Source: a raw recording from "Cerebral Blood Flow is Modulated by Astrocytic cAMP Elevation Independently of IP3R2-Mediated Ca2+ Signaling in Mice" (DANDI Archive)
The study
The authors ask whether raising cAMP in mouse cortical astrocytes changes vessel diameter, and whether calcium release through IP3R2 is needed. bPAC, a bacterial enzyme that makes cAMP under blue light, was expressed in astrocytes by AAV.

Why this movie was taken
It is one of many recordings of awake IP3R2 wild-type and knockout mice given blue light, collected to compare genotypes; startle sessions are another comparison. This is a male wild-type, 20 weeks, awake. Somatosensory cortex is seen from above with a one-photon macroscope (560 nm excitation, 5 Hz). A red astrocytic calcium indicator brightens as calcium rises; vessels are dark and single cells are not resolved. Left: fluorescence, fixed contrast. Right: smoothed change from the first 14 s (mid-grey none, white brighter, black dimmer; -39.6% to +39.6%). Blue light is on from 14.2 to 15.2 s; the even flash then is light leaking into the camera. The clip is an excerpt, 0 to 89.4 s, 150 frames about 0.6 s apart, each averaging 3 raw frames. Motion and bleaching are uncorrected; these and blood volume also alter brightness. Movement can leave paired bright and dark edges on the right. Scale not recorded.

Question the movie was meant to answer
Does astrocyte fluorescence, or the appearance of the vessels, change after the blue-light pulse, and if so when and where?

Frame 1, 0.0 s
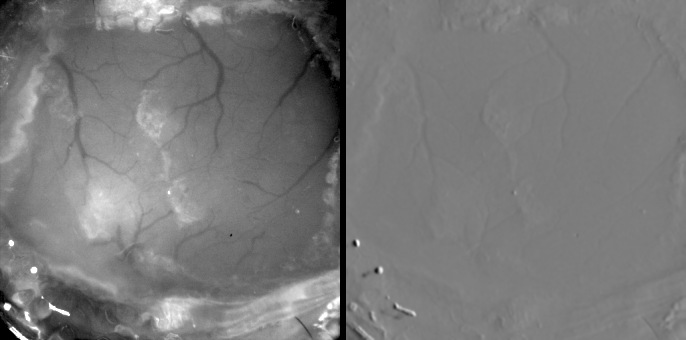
Astrocytes tile this patch of somatosensory cortex, and in general their endfeet wrap the arterioles, capillaries and venules, placing them between neurons and blood flow. They carry a calcium indicator, but single cells merge here, so the glow is a population signal. Branching surface vessels stand out dark, because blood lacks the indicator and haemoglobin absorbs strongly near 560 nm.

In astrocytes generally, transmitters such as noradrenaline act through Gq-coupled receptors to make IP3, which opens IP3R2 on the endoplasmic reticulum and releases calcium. cAMP is a separate messenger, normally raised by Gs-coupled receptors. Here bPAC will make it directly under blue light, and this wild-type mouse still has IP3R2, so the pulse tests whether cAMP alters astrocyte calcium or vessel calibre with that store route intact.

For now the astrocytes are at baseline: the change map is almost uniform mid-grey across the cortex. Faint relief along vessels and paired edges on specks at the window margin fit a slight shift of the awake animal's brain or head, not dilation. The brighter patches are absent from the change map, so they reflect steady differences, probably in expression or overlying tissue, rather than a calcium event.

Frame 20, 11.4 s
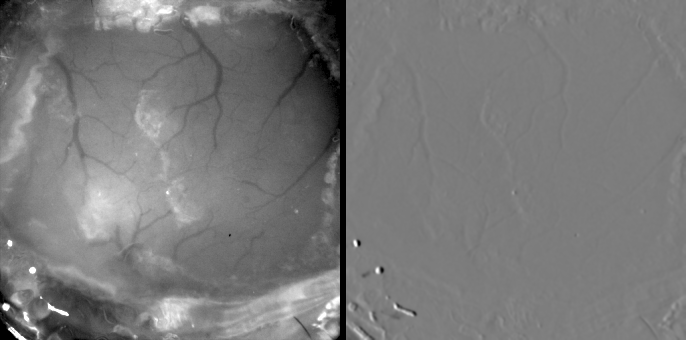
The astrocyte population has one small, brief rise and then stays close to its resting calcium level; the blue light has not yet come on, so bPAC has had no stimulus. The mouse itself is not still. From 1.2 to 1.8 s its vessels smear sideways in a brief movement, and later the vessels and margin specks settle slightly to one side, reversing the paired edges on the change map. That is displacement of the brain or head rather than a change in vessel calibre.

As the movement ends the cortex brightens by about 5%, peaking at 3.0 to 3.6 s and gone by 6.0 s, while tissue beyond its margin rises only about 1%. In awake mice, movement and arousal release noradrenaline, which raises astrocyte calcium through the IP3 route, so this is probably a small calcium event. Its brightness fades while the head keeps its position, which argues against displacement, although focus or blood volume may contribute. No lasting brightening or vessel widening follows, leaving a quiet baseline just before the pulse.

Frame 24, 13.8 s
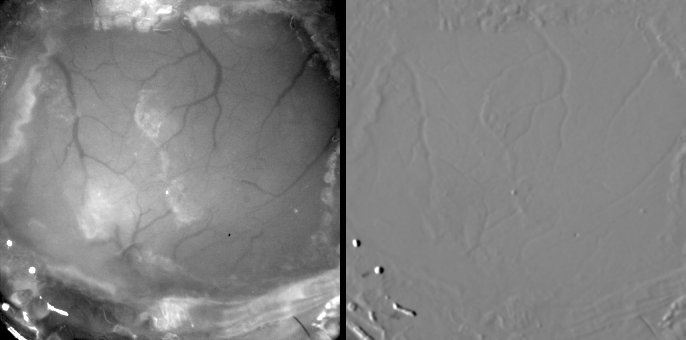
The mouse makes a second, larger movement just before the blue light, and the astrocytes are probably beginning to respond to it. At 12.6 s the vessels, the brighter cortical patches and the specks on the window margin all jump sideways together. This means the whole head has shifted under the microscope, and the strong paired edges along vessels are displacement rather than dilation or an astrocyte event. The specks appear doubled at 13.2 s, as the head returns within that averaged frame, and by 13.8 s the vessels are back in place with no evident change in width.

The cortex is now about 3% brighter than at 11.4 s and still climbing, much as it was after the first movement. The climb starts at 13.2 s, before the light, so light leak is unlikely to be its cause. Arousal-linked noradrenaline acting through IP3R2 could be raising astrocyte calcium, though a focus or blood-volume shift could contribute. bPAC has had no light yet, so any early rise after the pulse may carry a movement component.

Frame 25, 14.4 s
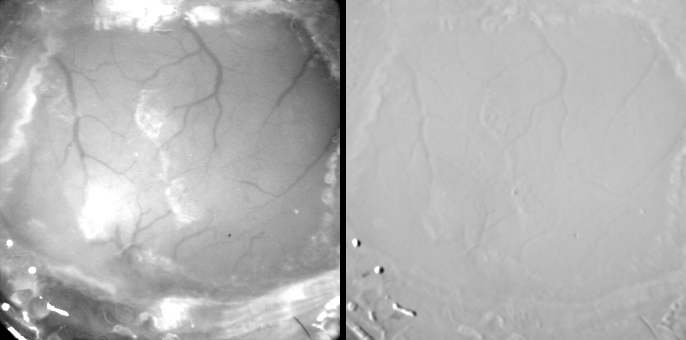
The blue pulse has reached the cortex, so bPAC in the astrocytes should now be starting to convert ATP into cAMP. Its light-sensing flavin domain switches on quickly, but cAMP has to accumulate before PKA or other targets could change calcium handling or vessel tone. The change map steps up almost evenly within one averaged frame, over the cortex and also over the tissue and skull margin around it. Astrocyte calcium would not be expected to rise so uniformly, or outside the cortex, so this is mainly the light flash. It would hide any small early calcium rise, including one from the recent movement.

The vessels brighten slightly less than the tissue around them, probably because blood absorbs light and carries no indicator; some blue-excited tissue fluorescence may contribute. Their branches keep the same width and course, with only faint displacement edges remaining, so no dilation or constriction is visible yet.

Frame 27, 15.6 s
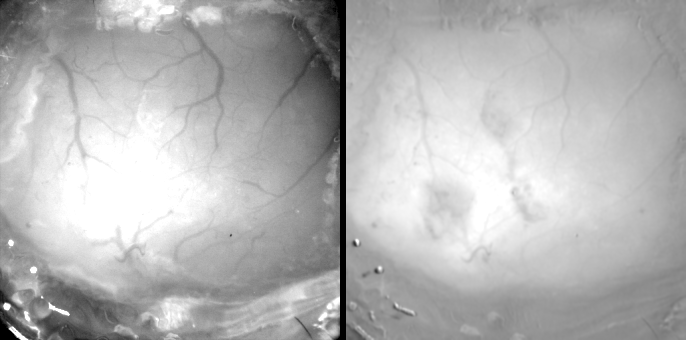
The astrocyte population now probably undergoes a large calcium rise. The tissue outside the cortex has fallen back toward mid-grey as the light leak ended, yet the cortex brightens through 15.0 s and further at 15.6 s, after the pulse. The rise is broad but uneven, strongest in the cortex between the two lower bright patches and weaker toward the far edge, perhaps reflecting expression or light dose.

cAMP from bPAC could trigger store release, but a startle to the light, or the preceding movement, could also drive noradrenaline and IP3R2. One wild-type recording cannot separate these. Some red indicators are themselves activated by blue light, but continued growth after the pulse makes that less likely to explain everything.

The bright patches rise proportionally less, consistent with steady overlying fluorescence diluting the signal, though detector saturation is possible. The vessels stand out against brighter astrocytes without a clear change in width.

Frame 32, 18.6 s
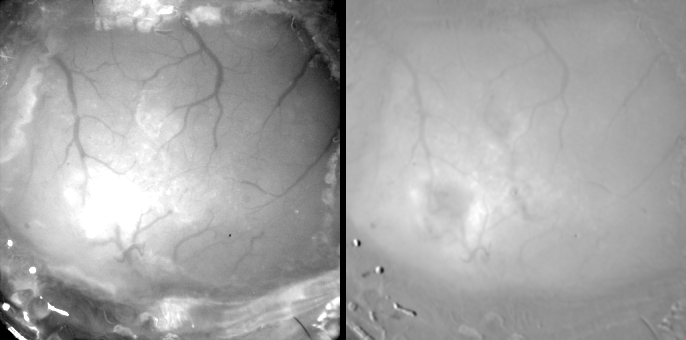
The astrocyte population reaches its calcium peak at about 16.2 s, roughly a second after the pulse, with the cortex some 31% above baseline. It then falls quickly to about 21% by 18.0 s and more slowly to 18% at 18.6 s. The peak passes the change map's upper limit around the lower bright patch, so its true height is hidden there. Growth so long after the light went off supports a cellular response rather than indicator photoactivation alone.

The cytosol is probably being cleared by SERCA and plasma-membrane pumps as IP3R2 release wanes. In neurons, the current that reports bPAC's cAMP halves only about 10 s after its peak (PMC8522238), so calcium may be falling while cAMP is still high; a brief startle-driven noradrenaline signal would also fit. Tissue flanking the patch and small mottled spots stand out as brightest now. Because the peak was clipped in the flanking tissue, this may simply be a stronger response there, perhaps from higher expression, rather than slower clearance.

The vessels stand out more sharply as the glow fades. Their contrast against the tissue is now about a fifth above baseline, its greatest so far, although the glow peaked two seconds earlier. Missing indicator in blood would instead track the glow, so the vessels may be absorbing more light, for example by holding more blood. The widths of the main branches have not changed measurably.

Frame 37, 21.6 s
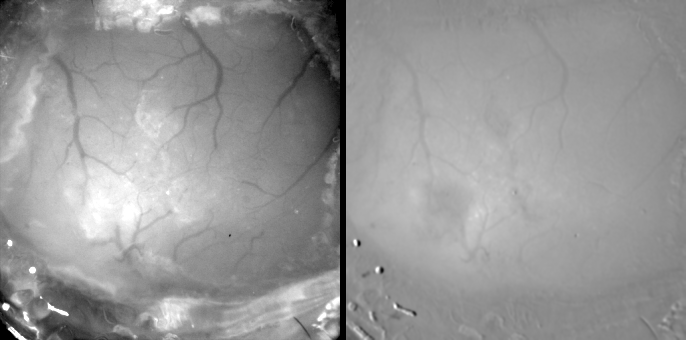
The astrocyte population pauses and then continues its return toward resting calcium, but has not reached it six seconds after the pulse. Fluorescence holds near 18 to 19% above baseline from 18.6 to 19.8 s, so release and clearance are briefly balanced, then falls to about 13% by 21.6 s. Pumps are then probably removing calcium faster than any remaining store release supplies it. If bPAC is still making cAMP, as its slow shut-off in other work suggests, high cAMP alone is not holding calcium at its peak.

The strip beside the lower bright patch and small bright spots remain the brightest areas. Yet the strip loses about a third of its signal from 18.6 to 21.6 s, the same fraction as the rest of the cortex and the patch itself. A stronger local response is therefore simply taking longer to subside; slower clearance is not needed to explain it.

The vessels stay darker than the tissue on the change map, and their contrast remains about 15% above baseline. Missing indicator in blood contributes, but the contrast still outlasts the glow, so extra blood absorption is possible, and more blood would also dim the cortex. No main branch has measurably widened.

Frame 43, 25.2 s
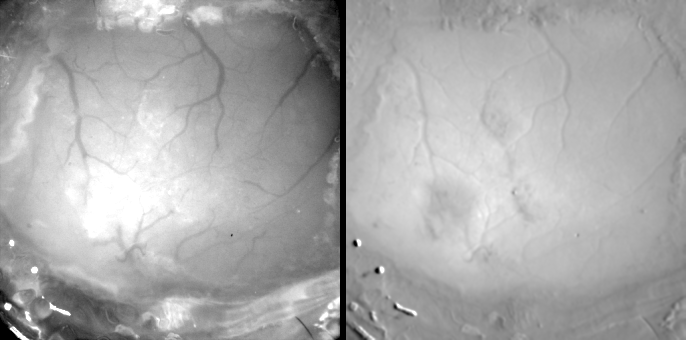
The astrocyte population has started a second, smaller calcium rise, this time without blue light. Its decline stopped at about 21.6 s: the cortex then stays near 13% above baseline and edges up by a percent before the head has clearly moved, so release is already matching clearance. Then the mouse moves, its head starting to shift within the 23.4 s frame and displaced most strongly at 24.0 s. As the vessels return, the cortex brightens at 24.6 s and reaches about 21% at 25.2 s, while tissue beyond the cortical margin rises far less. That confinement, and growth after the head has largely returned, favour calcium over displacement, though focus or blood volume may contribute.

Probably, arousal-linked noradrenaline is reopening IP3R2 through Gq receptors. The gain of about 8 percentage points compares with about 5 after the 1.8 s movement, so lingering cAMP might be priming the stores, or this bout was simply stronger. It also makes a movement or startle share in the first peak more plausible.

The vessels now carry bright edges and the margin specks have reversed theirs, so the head has settled slightly to the other side. Vessel contrast does not climb with this second glow, as missing indicator alone would predict, and no main branch changes width.

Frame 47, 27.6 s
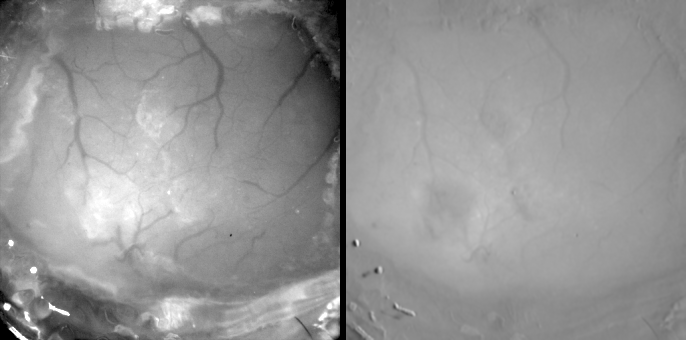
The astrocyte population ends its second calcium rise almost as quickly as it began. Fluorescence holds near its maximum from 25.2 to 25.8 s, then falls steadily across the cortex to only modestly above baseline at 27.6 s, while tissue beyond the margin changes little. A brief noradrenaline signal is probably fading, letting IP3R2 close and SERCA refill the stores. This event is smaller than the first, perhaps because the stores or receptors had only partly recovered, or because the arousal was weaker. Its rapid end again argues that any remaining cAMP does not hold calcium high by itself.

The lower bright patch still shows a smaller proportional rise even though it is no longer clipped in the fluorescence view. This favours dilution by steady fluorescence over saturation as the reason it lags.

Bright vessel edges fade as the head settles back, leaving vessels slightly darker than their surroundings, without visible widening or narrowing.

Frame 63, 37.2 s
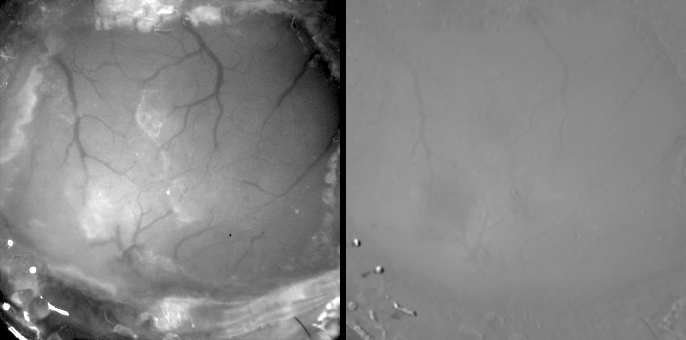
The astrocyte population drifts down toward rest until about 30.6 s, then makes a third calcium rise with another movement. The cortex turns upward slightly at 31.2 s, before the smear. At 31.8 and 32.4 s the vessels and margin specks appear doubled as the head shifts within each averaged frame, so calcium cannot be judged there. By 33.0 s the head is back, and the cortex peaks at about 16% above baseline at 33.6 s while tissue beyond its margin rises only a few percent. This peak is lower than the second, but the gain, about 8 percentage points, is similar. The rise is fading by 35.4 s and mostly gone by 37.2 s.

A second movement-linked rise without blue light strengthens the arousal explanation: noradrenaline probably opens IP3R2 briefly, then pumps clear the calcium. The 1.8 s movement, before any light, gave a gain of about 5 points, so residual cAMP could be amplifying these responses modestly, but stronger arousal would do the same.

The vessels stay faintly dark on the change map although little glow is left. Their contrast did not climb with this surge, so missing indicator in blood explains it poorly; extra blood or a focus shift remain possible, but no main branch measurably widens.

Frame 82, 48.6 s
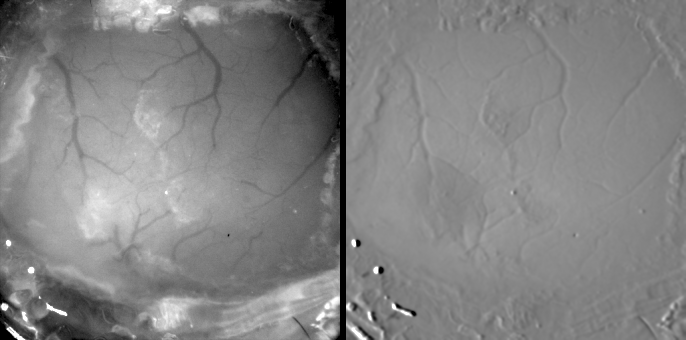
The astrocyte population makes only one more small rise and otherwise settles slowly. From about 4.5% above baseline at 38.4 s the cortex brightens to nearly 8% at 39.6 to 40.2 s, then drifts back to about 4.5% by 45 s. The head does not jump and tissue beyond the margin barely changes, so displacement is an unlikely cause. In visual cortex, astrocyte calcium follows changes in arousal even while mice are stationary (PMC10089924), so a small noradrenaline signal without movement is a plausible trigger; a blood-volume change would look similar.

bPAC's activity has likely decayed substantially by now, and phosphodiesterases should be removing cAMP, although the movie cannot show either. The small residual brightness could be lingering calcium, but slow focus or blood-volume changes cannot be excluded.

The animal's head drifts gradually, then shifts more clearly at 48.0 to 48.6 s: paired edges strengthen together on vessels, patch borders and margin specks. No calcium rise accompanies this shift yet. The lower bright patch brightens less than the cortex flanking it, which fits dilution by steady overlying fluorescence, perhaps with some bleaching. The vessels stay slightly more contrasted than at the start, and their widths show no measurable change.

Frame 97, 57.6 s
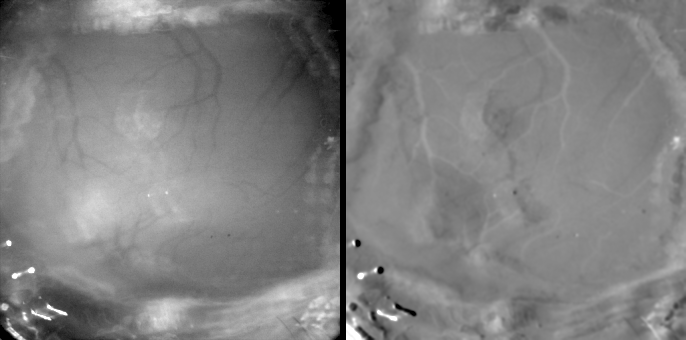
The astrocyte population completes its slow return to rest: the cortex fades from about 4.5% above baseline at 48.6 s to about 1% by 55 to 56 s, so clearance slightly outpaces release, or blood volume and bleaching are dimming it. The faint variation around 51.6 to 52.8 s is well under 1% and is no event. The posture shift seen at 48.6 s persists and deepens slightly, with the same paired edges on vessels and margin specks, yet no surge follows. A sustained small displacement therefore does not itself mimic the earlier surges, which supports a real astrocyte response in those.

At 57.0 s the mouse makes a large, fast movement that continues into 57.6 s. Vessels, cortical patches and margin specks appear doubled because the head occupied different positions within each averaged frame. Bright vessel tracks could suggest endfoot calcium, but tissue light moving over the vessels' usual positions explains them better. Neither calcium nor vessel width can be judged here. If arousal-linked noradrenaline drives the surges, this bout tests whether another follows within a few seconds.

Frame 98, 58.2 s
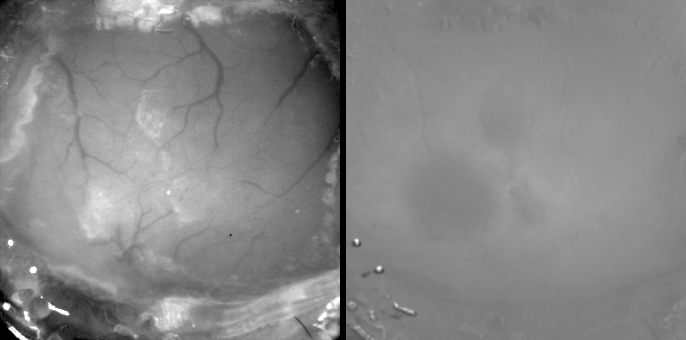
The astrocyte population is probably starting a fourth calcium rise, within about a second of the large movement. The head has returned almost to its baseline position, so the paired edges have nearly gone and brightness can be judged again. The cortex is modestly and broadly brighter than baseline, while tissue beyond its margin stays close to mid-grey. If this is calcium, the arousal explanation fits best: noradrenaline acting through Gq receptors to open IP3R2, with no blue light for over 40 s. One averaged frame cannot exclude a focus or blood-volume change, so continued growth with the head still would be the stronger evidence.

The bright patches stay near baseline as their surroundings brighten, again consistent with steady fluorescence diluting the astrocyte signal.

The bright vessel tracks vanish as the head returns, confirming displacement rather than endfoot calcium. The vessels regain their sharp outlines, with no evident dilation or constriction.

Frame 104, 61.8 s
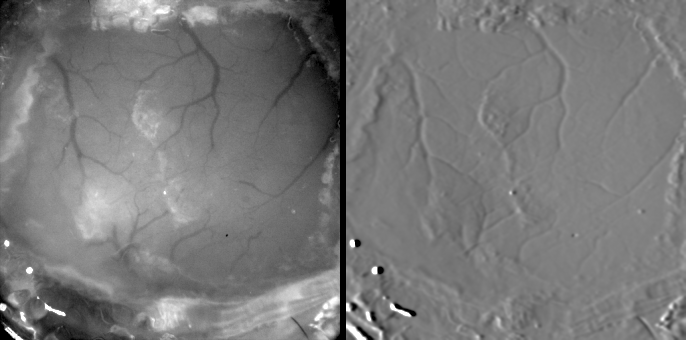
The astrocyte population completes its fourth, small calcium rise and is back near rest by 61.8 s. The cortex brightens a little further at 58.8 s with the head still close to its baseline position, while tissue beyond the margin barely changes. This slight growth favours calcium over displacement, although a blood-volume or focus change remains possible. From 59.4 s the head shifts again and largely holds its new position, yet the glow keeps falling smoothly, so the shift alone cannot explain the decline. Probably the noradrenaline signal was brief, IP3R2 closed, and pumps cleared the cytosol within about three seconds.

Another movement-linked rise, more than 40 s after the pulse, makes arousal a sufficient trigger without fresh bPAC activation, though residual cAMP could still contribute.

The contrast between the lower bright patch and its surroundings shrinks as the surge subsides, as dilution by steady fluorescence predicts. Vessels now carry displacement edges, but their branches show no convincing dilation or constriction.

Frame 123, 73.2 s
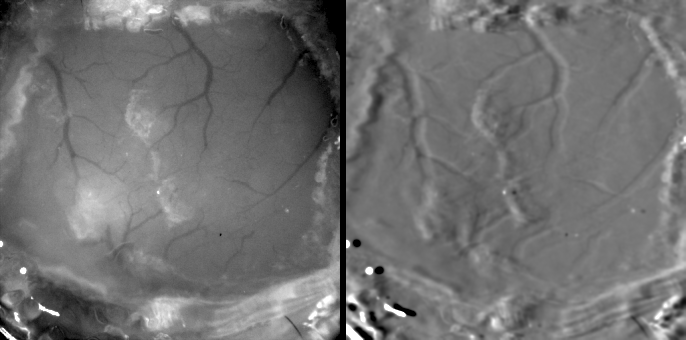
The astrocyte population stays close to resting calcium, with at most a slight response to a new movement. Until 67.2 s the mouse holds its posture and the cortex lies 2 to 3% below its starting brightness, with release and clearance probably balanced again. At 68.4 s the head jumps farther and by 69.6 s has settled: vessels, bright patches and margin specks are all offset together. The cortex brightens by only 1 to 3%, most around 69.6 s. It then dims by 2 to 4% by 73.2 s while the head is still, so displacement cannot explain the fading.

This could be a small calcium event, but blood volume could produce a change of this size. It is clearly weaker than the rise after 57.0 s: this shift may have carried less arousal and noradrenaline, stores or receptors may still have been recovering, or any cAMP priming may have faded. The slow overall dimming probably reflects bleaching or blood volume as well as calcium settling.

The vessels' bright tracks mark where they used to lie, and the main branches keep their width.

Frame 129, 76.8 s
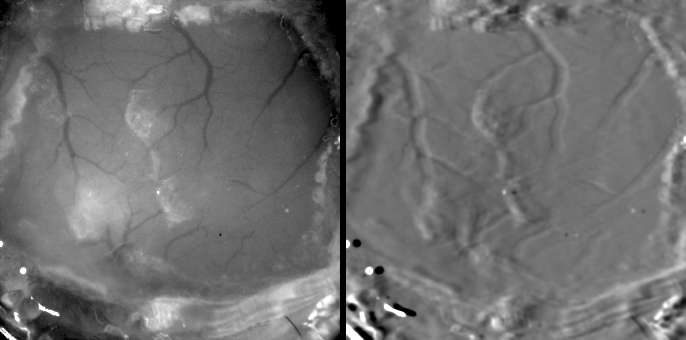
The astrocyte population stays at rest, with no visible calcium event over these 3.6 s. The mouse holds the shifted posture it took up after 68.4 s: vessels, bright patches and margin specks keep the same offset, and the cortex remains even, about 4 to 5% below its starting brightness. Release through IP3R2 and clearance by pumps are probably balanced. The shortfall could be bleaching, focus or blood volume as readily as lower calcium.

The earlier surges appeared within one or two seconds of a movement, so a delayed surge after the 68.4 s shift now looks unlikely. Holding a new position does not itself drive the astrocytes; a brief, strong arousal may be needed. About a minute after the pulse, the movie also shows no sustained calcium plateau left by bPAC activation. The vessel branches keep their width, with no late dilation or constriction visible at this resolution.

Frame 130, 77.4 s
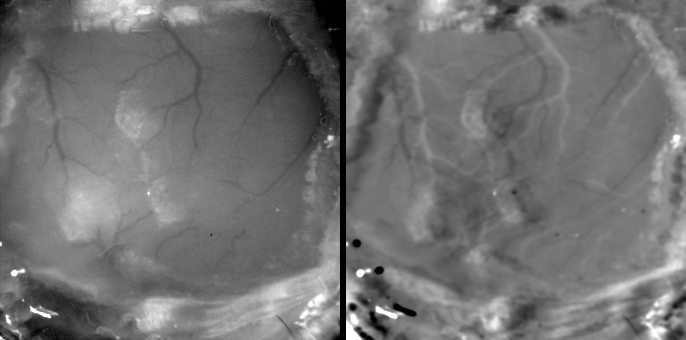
The mouse breaks its held posture with a new, fast movement, but the astrocyte population has not visibly responded yet. Vessels, bright patches and margin specks all jump farther in the direction of the earlier offset. One margin speck is drawn out into a dumbbell, so the head was still moving within this averaged frame. The cortex between the vessels stays close to its brightness at 76.8 s, and the larger light and dark areas around the patches are their displaced outlines rather than local calcium release.

The vessels have now moved clear of their baseline positions, so each appears as a bright track where it used to lie beside a dark copy where it lies now. Neither is endfoot calcium, and the branches show no evident dilation or constriction.

Earlier abrupt movements were followed by a calcium rise within one or two seconds, probably through noradrenaline and IP3R2. If this bout is equally arousing, a broad rise should follow shortly, more than a minute after the pulse.

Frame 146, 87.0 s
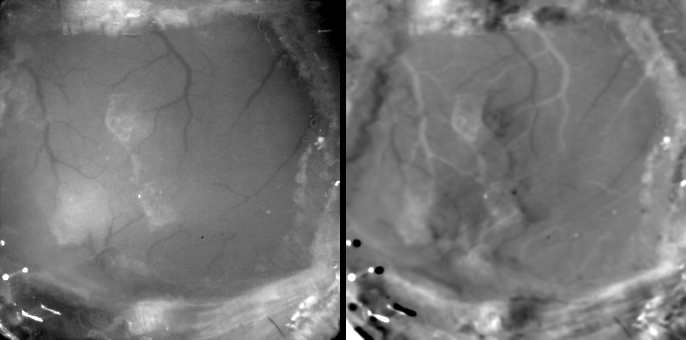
The astrocyte population stays near rest, and no calcium rise comparable to the earlier ones follows the 77.4 s movement. The cortex brightens by only about 1% at 78.6 to 79.8 s and is back by 81.0 s while the displaced vessels are almost stationary. At locomotion onset, blood changes alone alter calcium-insensitive GFP by about this much in cortex (PMC12119086), so it need not be calcium. This bout may have released less noradrenaline, the astrocytes' stores or receptors may have been less responsive, or any cAMP priming may have faded; the movie cannot separate these.

At 86.4 s the mouse moves again, and it is still moving at 87.0 s. The margin specks stretch into dumbbells because the head swings within the averaged frames, and the vessels are blurred and displaced farther. No broad calcium rise can be judged yet, and with the vessels smeared these frames cannot show whether their calibre changed; during the preceding hold the main branches kept their width.

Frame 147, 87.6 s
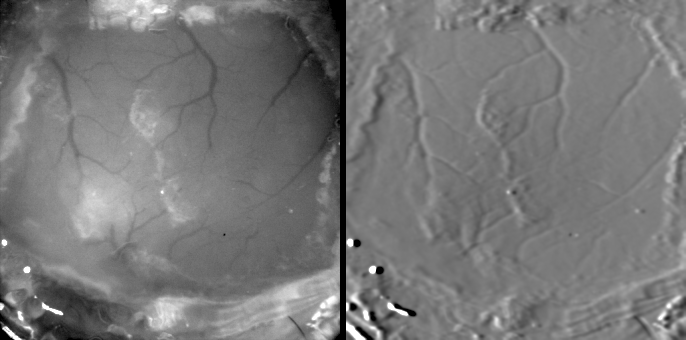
The astrocyte population may be starting a small response to this movement, but the frame cannot settle it. The mouse's head has swung most of the way back toward its baseline position, so vessels, bright patches and margin specks are sharp again and brightness can be judged. The cortex is about 2% below its starting level, some 2 to 3% brighter than during the long hold before the movement. Tissue beyond the margin has brightened too, by a little over 1%, so part of the gain comes from the return of the head, through lighting or focus. At the same stage after the 57.0 s movement the gain was nearly 5%. Growth over the next second or two with the head still would be better evidence that noradrenaline is acting through IP3R2.

The separated bright tracks and dark vessel copies have collapsed into narrow paired edges, confirming displacement. The main vessel branches show no lasting change in width, more than 70 s after the pulse.

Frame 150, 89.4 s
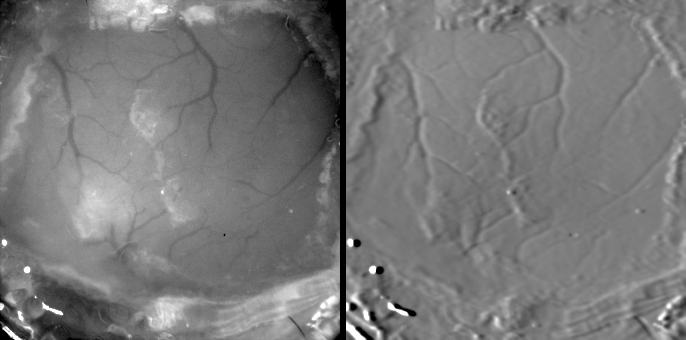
The astrocyte population ends the excerpt near resting calcium, with at most a small rise after the 86.4 s movement. With the head almost still, the cortex gains about another 1%, up to 2% in the part farthest from the lower patches, until 88.2 to 88.8 s and has barely begun to fade by 89.4 s. The timing fits a weak noradrenaline response through IP3R2, but blood volume or the preceding return of the head could account for much of it. It remains smaller in most of the cortex than the rise after 57.0 s; noradrenaline release may have been weaker, the IP3R2 response less available, or any cAMP priming gone.

Across the movie, calcium probably surged most strongly just after the blue pulse. Movement-linked rises of about 5% preceded the light at 3 s, grew to about 8 percentage points near 25 and 33 s, returned to about 5 near 58 s and were small afterwards, with no sustained plateau. The main surge's timing fits bPAC-triggered release, a startle or both; separating them needs the knockouts and light controls. The surface vessels keep their width, although small or deeper calibre changes could be missed at this resolution.

